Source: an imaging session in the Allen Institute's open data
# One picture in eight sets off a sustained surge of inhibitory activity in a patch of mouse visual cortex

Every couple of minutes, most of the inhibitory neurons in this patch of visual cortex grew more active together, stayed so for several seconds or tens of seconds, and subsided. The surges look like spontaneous swings of arousal. In fact nearly all the large ones followed one of the eight photographs that the mouse was being shown. That picture moved the cells in much the same direction as showing no picture at all, and many of these neurons, especially near the surface, were most active when there was nothing to see. A small, mostly deeper group did the opposite, and it carried the clearest account of what was on the screen.

The hour also contained a natural experiment. Halfway through, the mouse abruptly gave up its task and ran faster. Some of its inhibitory cells shifted to new levels of activity, but the population went on reporting the pictures.

## The circuit and the experiment

Cortical inhibitory neurons come in several families. Parvalbumin (PV) cells inhibit the cell bodies of excitatory neurons. Somatostatin (SST) cells inhibit their dendrites, and also other inhibitory cells. VIP cells mainly inhibit SST cells. Layer 1, just under the surface, has its own residents, many marked by the gene Ndnf. In this mouse, a five-month-old male, the calcium indicator jGCaMP8s was targeted to all inhibitory neurons. The families were therefore seen together but unlabelled, and every family name given to a group below is a guess.

A two-photon microscope followed eight planes of primary visual cortex, each 400 µm square, from 36 to 327 µm deep, at 9.5 frames per second. It yielded 532 cell bodies with clear signals, a handful of which may be the same cell seen in two planes. “Activity” means fluorescence, usually as a percentage above or below the cell's ordinary level during the task. It is a slow, indirect measure of firing. “Calcium events” are its fresh rises, with the slow decay taken out.

The mouse was at the training stage that introduces natural pictures. A picture flashed for 250 ms, every 750 ms, typically 13 times, and then another took its place. Licking just after a change earned water, and ten misses in a row brought a free drop. For 31 minutes the mouse caught 92 of 123 changes (75%), with a median reaction time of 0.42 s, and licked at 11% of the repeats on which a change could have come. Afterwards it caught 5 of 149. It ran for about 90% of the hour. All the measurements below come from this one session.

## One picture lifts three quarters of the cells

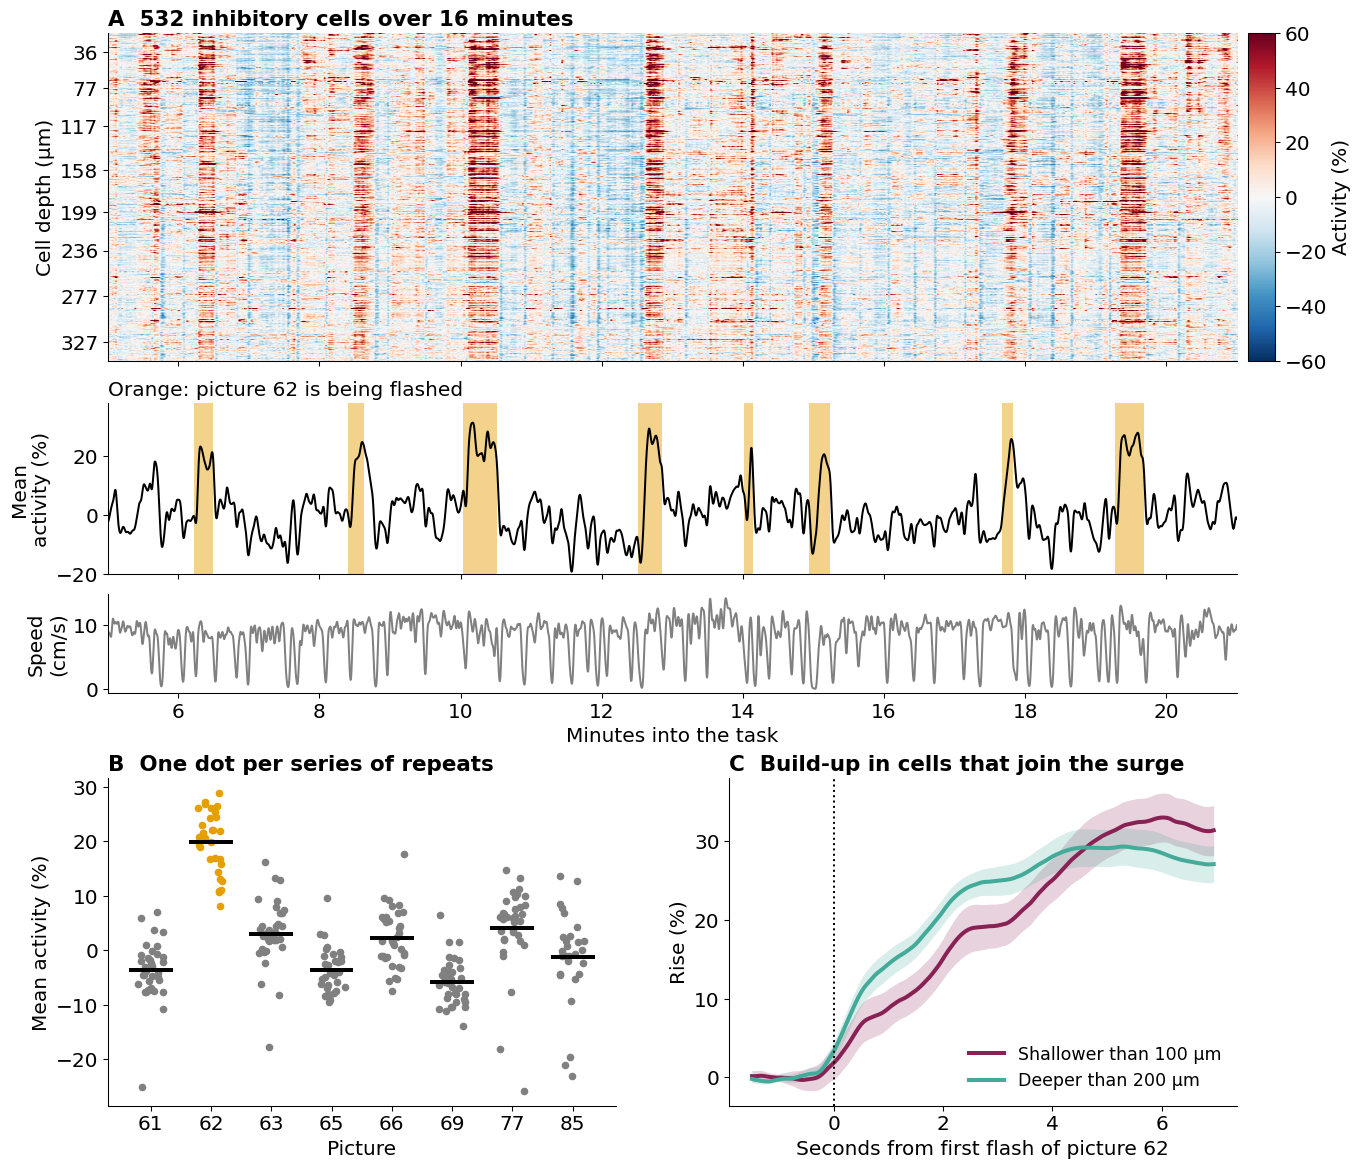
Mean activity rose more than 20% above its ordinary level in 27 separate surges. Of these, 24 came during the picture numbered 62 in the Allen Institute's set, which occupied only 12% of the task (panel A). Once it had been repeated a few times, this picture held the population about 20% above the level for the other seven. None of those raised it by more than about 4% (panel B).

Picture 62 reliably raised 404 cells (76%) and lowered 55. It was the most effective picture for 366 cells (69%), where an even split would give about 67. The same cells responded in both halves of the hour: their effects correlated at 0.87. During settled, lick-free viewing, picture identity predicted 50% of the variation in mean activity in held-out stretches, and running predicted about a tenth. With changes and drinking stops included, the shares were 29% and 22%.

The surge was a sustained state. It was as large at the end of the grey gap (22%) as during the flash (20%), which also rules out stray light from the screen. Fluorescence took several flashes to build (panel C). Participating cells deeper than 200 µm reached half their rise in about 1 s, and those in the top 100 µm took 2.1 s. Much of this delay is probably calcium accumulating. Calcium events in the deep cells reached their full level with the first flash, whereas the top cells began at about 60% and climbed for some four seconds.

The mouse gave little sign of excitement. While working, it ran at 10.1 cm/s during picture 62 and at 10.1 cm/s during the others, and it made no more false licks. After quitting, it ran about a tenth faster during this picture. The surrounding mesh of labelled fibres, the neuropil, brightened by 9%, too little to explain the cell bodies. The pupil was not available, so a covert change in arousal remains possible. The likelier cause is visual, and the cells' behaviour without pictures suggests what it is.

## Upper cells prefer an empty screen

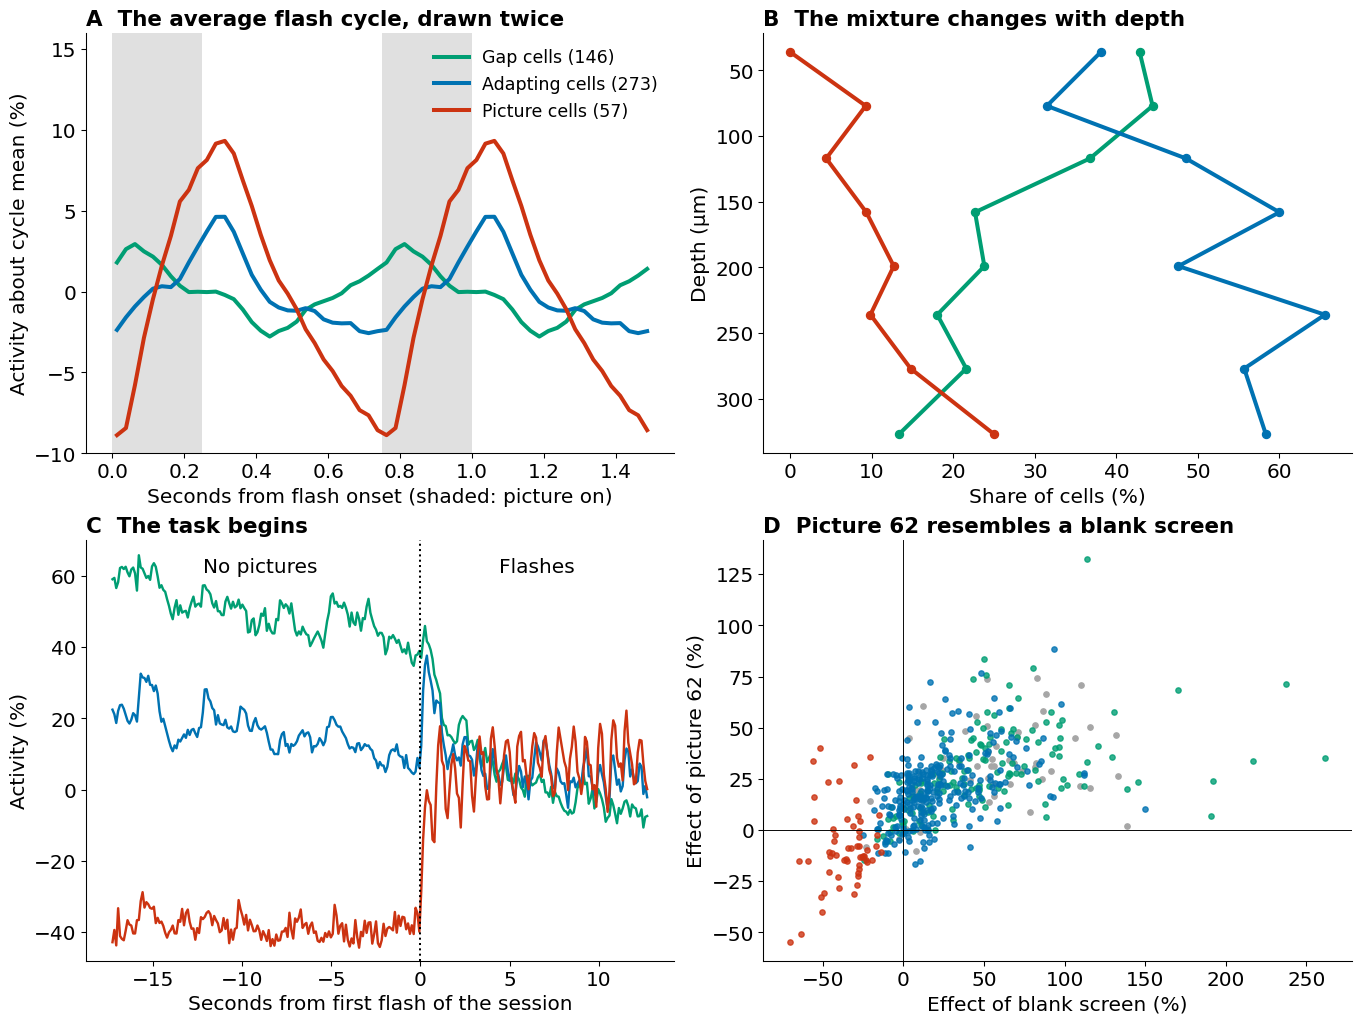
The cells differed in when they were active within each flash cycle (panel A). Three groups summarise this, although they grade into one another and leave 56 cells unassigned.

**Gap cells** (146, or 27%) climbed through the grey interval, peaked about 60 ms after the next picture appeared, and were then pushed down. **Picture cells** (57, or 11%) were driven by flashes and fell by more than 10% whenever the stream of pictures was absent. They began rising within about 60 ms of each onset and swung by 18% per cycle. **Adapting cells** (273, or 51%) were the remaining flash-driven cells. They swung by 7% and responded far more to a new picture than to a repeat.

The mixture changed with depth (panel B). Gap cells made up 44% of the cells in the top 100 µm and 18% of those below 200 µm. Picture cells were absent from the top plane and made up a quarter of the deepest.

About 20 s without pictures, presumably a plain grey screen, preceded and followed the task. In these two periods the median gap cell was roughly 40 to 50% more active than during the task. The first flashes brought the gap cells down within a few seconds (panel C). Across all cells, the blank screen raised activity by an average of 58% in the top 100 µm but only 7% below 200 µm. Each cell behaved similarly at the two ends of the hour (rank correlation 0.79), so this was not just the start of imaging.

VIP cells are known to be suppressed by familiar pictures in this task, though driven by novel ones, and to ramp up when pictures are withheld (Garrett et al., 2020, eLife). How familiar these pictures were is unknown, but gap cells probably include VIP cells, along with layer 1 cells. Their ramp need not express anticipation of the next flash or of water. Recovery from suppression would produce the same shape, and the ramp was nearly as large after the mouse quit (3.0%, against 3.5% before). The mouse slowed by 1 to 2 cm/s at the average flash, but the ramp was just as large when it did not. The ramp may still need locomotion, since it all but vanished during the 61 lick-free repeats that found the mouse standing still.

## The surge resembles a release from suppression

Cells that preferred the blank screen tended to be the cells that picture 62 lifted (panel D above). The rank correlation was 0.66, and it held within every plane. For the other seven pictures it lay between −0.48 and 0.29. During picture 62, gap cells rose by 29% and adapting cells by 20%. Most picture cells did not join in. As a group they fell by about 8%, although that fall appears only after allowing for the brightening neuropil around them.

Other work offers a mechanism. In visual cortex, SST cells prefer high contrast, whereas VIP cells prefer low contrast and are suppressed by high contrast (Millman et al., 2020, eLife). In auditory cortex, SST cells increasingly suppress layer 1 Ndnf cells as sounds grow louder (Abs et al., 2018, Neuron). My guess is that picture cells are largely SST cells, and that picture 62 offers little contrast in the part of the visual field that this patch serves. It would then excite the circuit without recruiting the suppression that other pictures bring. The pictures themselves were not available to check this.

Two results show that this account is incomplete. First, pictures 61 and 77 lowered the picture cells just as much, by about 9%, yet moved the gap cells by only −1% and +5%. If picture cells restrain the others, particular members must matter more than their average. Second, cells below 200 µm rose more for picture 62 (14%) than for the blank screen (7%), while the top cells rose much less (23% against 58%). Picture 62 probably supplies some excitation of its own.

## Most cells fluctuate together, but picture cells stand apart

Inhibitory activity was dense. About half the cells showed a calcium event in any one flash cycle. On a sparseness scale from 0 (equal activity for all pictures) to 1 (activity for only one), the median cell scored 0.27. During settled viewing, a single shared pattern accounted for 33% of all variation from flash to flash.

With the effects of picture and running set aside, pairs of cells still correlated at 0.15 on average. Distance mattered little. Pairs in different planes correlated at 0.17 when less than 50 µm apart sideways, and at 0.13 when more than 300 µm apart. Group mattered more. Gap cells correlated with one another at 0.20, adapting cells at 0.22, and the two groups with each other at 0.17. Picture cells correlated among themselves at 0.12, but at only 0.04 with adapting cells and 0.00 with gap cells.

Most of the population thus seems to share a broad input, perhaps pooled local excitation or a neuromodulator, that shows less in the picture cells. Picture and gap cells were the least correlated pairing however much neuropil was subtracted. The zero itself depends on that subtraction (0.22 with none), so it says little about whether they inhibit each other.

## A few cells are enough to name the picture

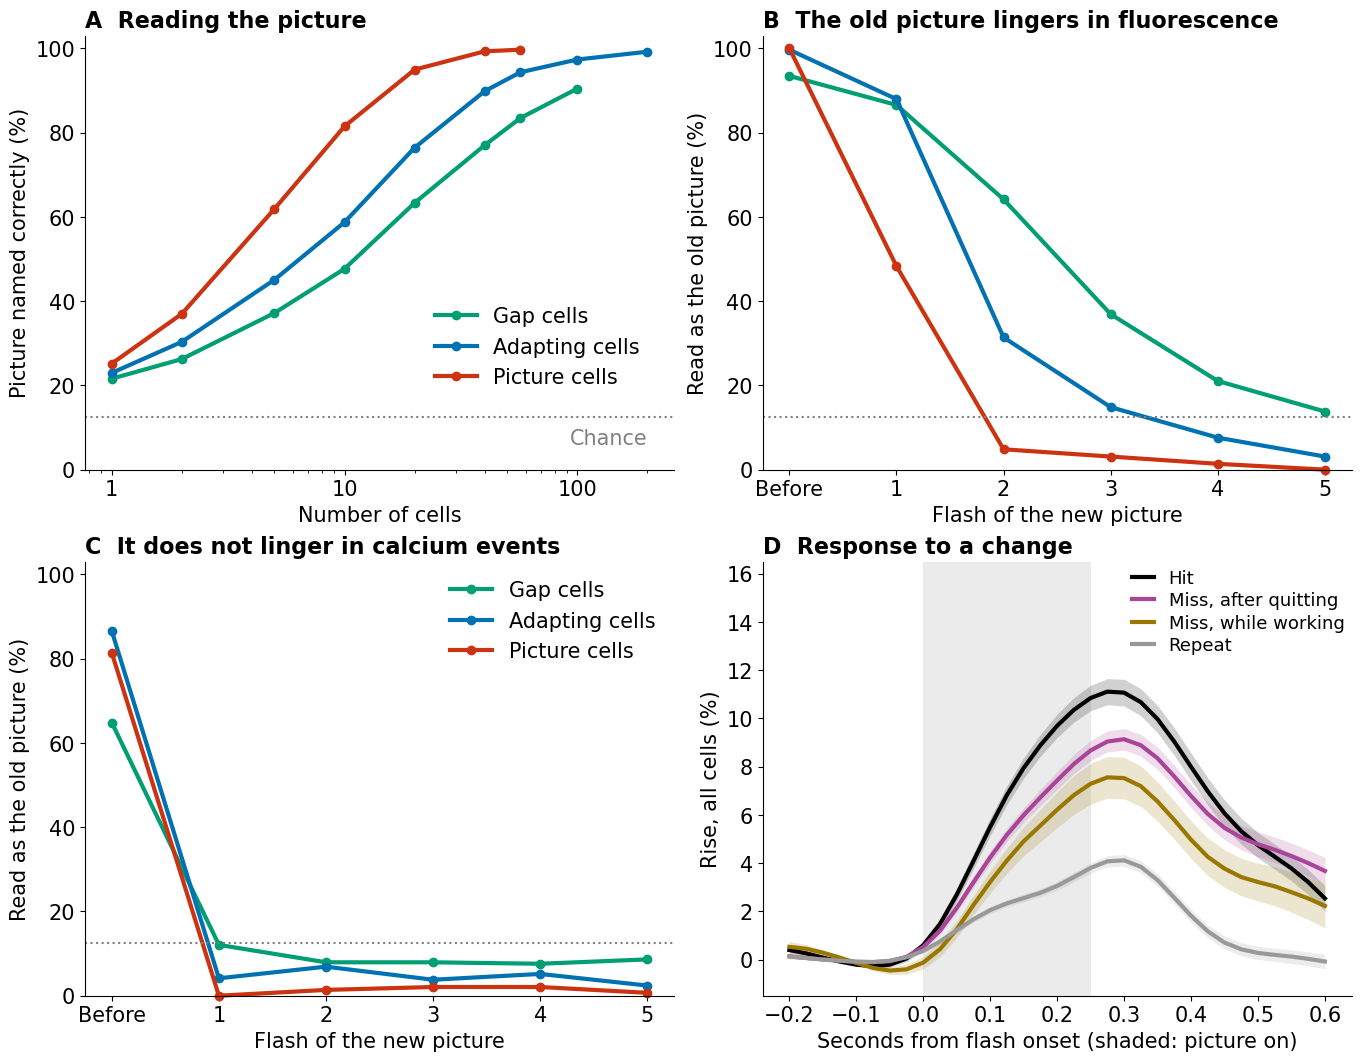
Broad tuning did not mean little information. Activity during a single repeated flash identified the picture, out of eight, on 99.7% of held-out flashes (14% with shuffled labels). Ten random cells gave 61% and forty gave 91%. Ten picture cells gave 81%, ten adapting cells 59% and ten gap cells 48% (panel A). The picture cells' larger responses probably explain part of their lead.

The fluorescence outlasted the flash. At the very end of the grey gap, it still identified the preceding picture 99% of the time. On the second flash after a change, picture cells pointed to the old picture on 5% of occasions, adapting cells on 31% and gap cells on 64% (panel B). That order matches how slowly their signals faded, with time constants of about 1.3, 2 and 2.5 s.

In calcium events the lag all but disappeared (panel C). All three groups switched on the first flash, when even gap cells named the new picture 60% of the time and the old one only 12%. The population's rise during that flash identified the new picture about 95% of the time. The cells thus take up a new picture at once. The trace of the old one is probably leftover calcium, although slowly waning firing would look the same.

## The change response is larger when the mouse catches it

A new picture raised mean activity by 8.3% within 300 ms, against 3.4% for a repeat, and 394 cells (74%) showed a reliable boost. Adapting cells responded 2.6 times as strongly to a change as to a repeat, and picture cells only 1.4 times. Even gap cells rose briefly. Recovery from picture-specific adaptation in the cells' excitatory inputs is the simplest explanation. Change was harder to read than identity: 20 cells told a change from the preceding repeat 73% of the time, and all 532 reached 85%.

While the mouse was working, the rise was 10.0% on hits and 6.5% on misses (panel D above). The neuropil rose too, but removing its whole signal still left 6.5% and 3.8%. The difference survived allowance for picture, prior activity and prior running speed. It was present within 200 ms, well before the lick. Activity before the change did not predict the outcome. Movement may contribute, because the mouse braked before licking. However, false licks at repeats came with similar braking and a rise of only 5.0%, against 3.8% for ignored repeats in the same period. A stronger sensory response may make detection more likely, or attention may enhance both. Size alone did not decide: picture 69 evoked the smallest rise (5%) and was caught 12 times in 15, whereas picture 77 evoked nearly 10% and was caught 4 times in 14.

## Drinking quiets the cells, largely because the mouse stops

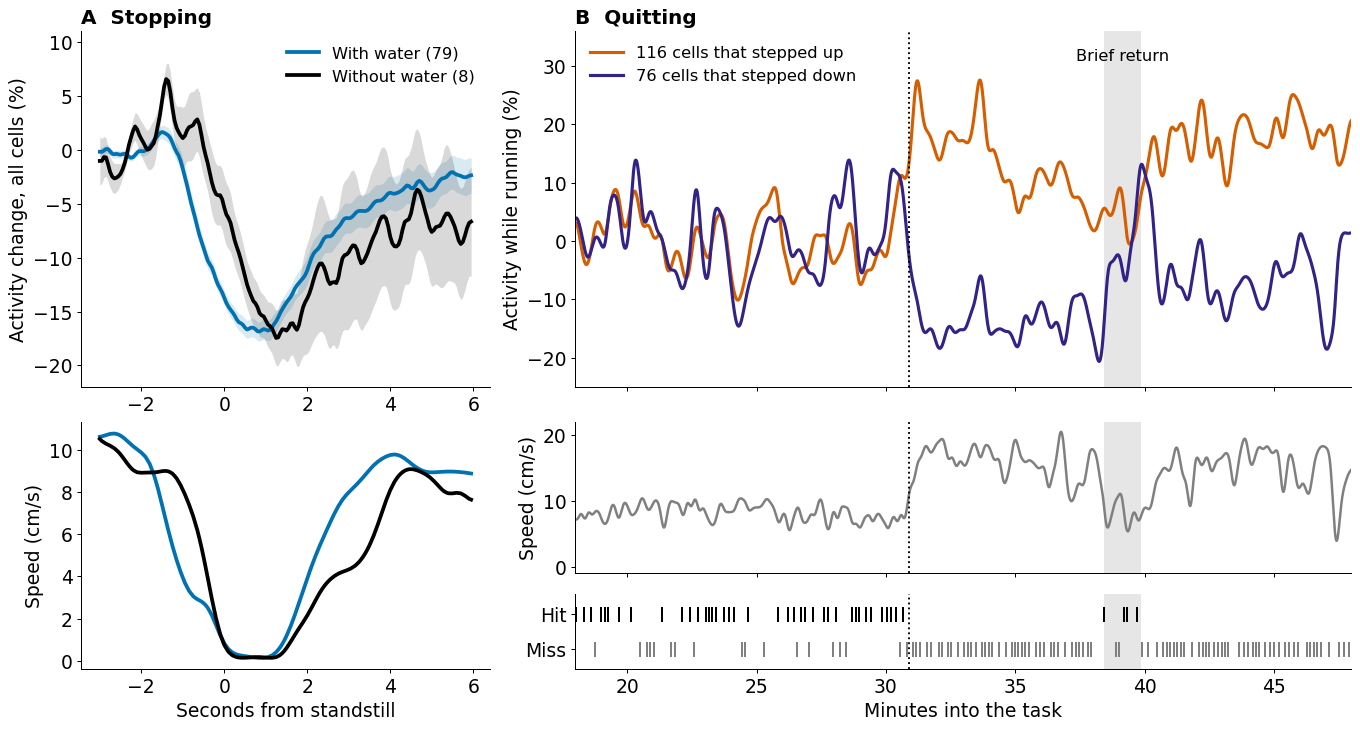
Between 1.5 and 3 s after a caught change, mean activity was down by 15%. In all, 482 cells (91%) fell reliably and only nine rose. This is unexpected, since reward activates most VIP cells across the cortex during early learning of an auditory task (Szadai et al., 2022, eLife).

The mouse stopped running to drink. Activity dropped by 15% in 79 stops with water, and by 15% in eight stops without water or licking (panel A). The eight all came late in the session, so the comparison is rough, but the cells' dependence on speed away from water and licking also predicted about 70% of the fall. The neuropil dimmed too, but 94% of cell bodies still fell with its whole signal removed. The probable cause is withdrawal of the excitation and neuromodulation that accompany locomotion. A smaller reward signal could be hidden beneath so large a fall.

## Quitting rearranges some cells without blinding the population

At 31 minutes, after drinking about 0.9 ml, the mouse stopped responding and sped up from about 10 to 16 cm/s. It was neither drowsy nor indifferent to water, for it promptly drank 13 of the 14 free drops that followed. Mean inhibitory activity stepped by only 2%. Beneath that average, 116 cells stepped up by more than 10% and 76 stepped down by as much (panel B), about twice as many as at an arbitrary moment. The median cell moved by only 7%, but 50 moved by more than 25%, against about eight at arbitrary moments. Cells that stepped down were mostly superficial: they made up 21% of cells above 200 µm and 4% of those below.

Deep cells also brightened gradually through the hour, by 30 to 50%, for unknown reasons. That drift cannot explain an abrupt step in two directions, and the focal planes ended within 1.5 µm of where they began. The step was also reversible. Near minute 39 the mouse slowed to its old pace, returned to the task and earned four rewards. The lowered cells recovered and the raised ones had already faded, so the separation between them shrank from 30 percentage points to 7. It reopened to 25 when the mouse quit again.

Running speed may explain about half of this. The cells that stepped down also tended to fall with faster running later on, and a spell of slow running without licking left a separation of only 17 points. Engagement and gait cannot be fully separated here. Inhibitory subtypes are known to respond to behavioural state in opposite directions (Bugeon et al., 2022, Nature), so a single shift in neuromodulation could plausibly produce both signs.

Vision carried on through the switch. The activity patterns from the working half identified 96% of pictures in the idle half. Ignored changes still raised activity by 7.6%, and could be told from repeats 82% of the time, against 90% for hits. The mouse even slowed by about 2 cm/s more at changes it no longer answered than at repeats. The failure to lick therefore probably arose beyond this circuit, in the decision to act.

In this patch of cortex, the overall level of inhibitory activity depended far more on which picture was showing, and on whether the mouse was moving, than on whether it was doing the task. Whether picture 62 has the same power elsewhere is open. If local contrast is the cause, a patch that looks at another part of the screen may well surge for a different picture.

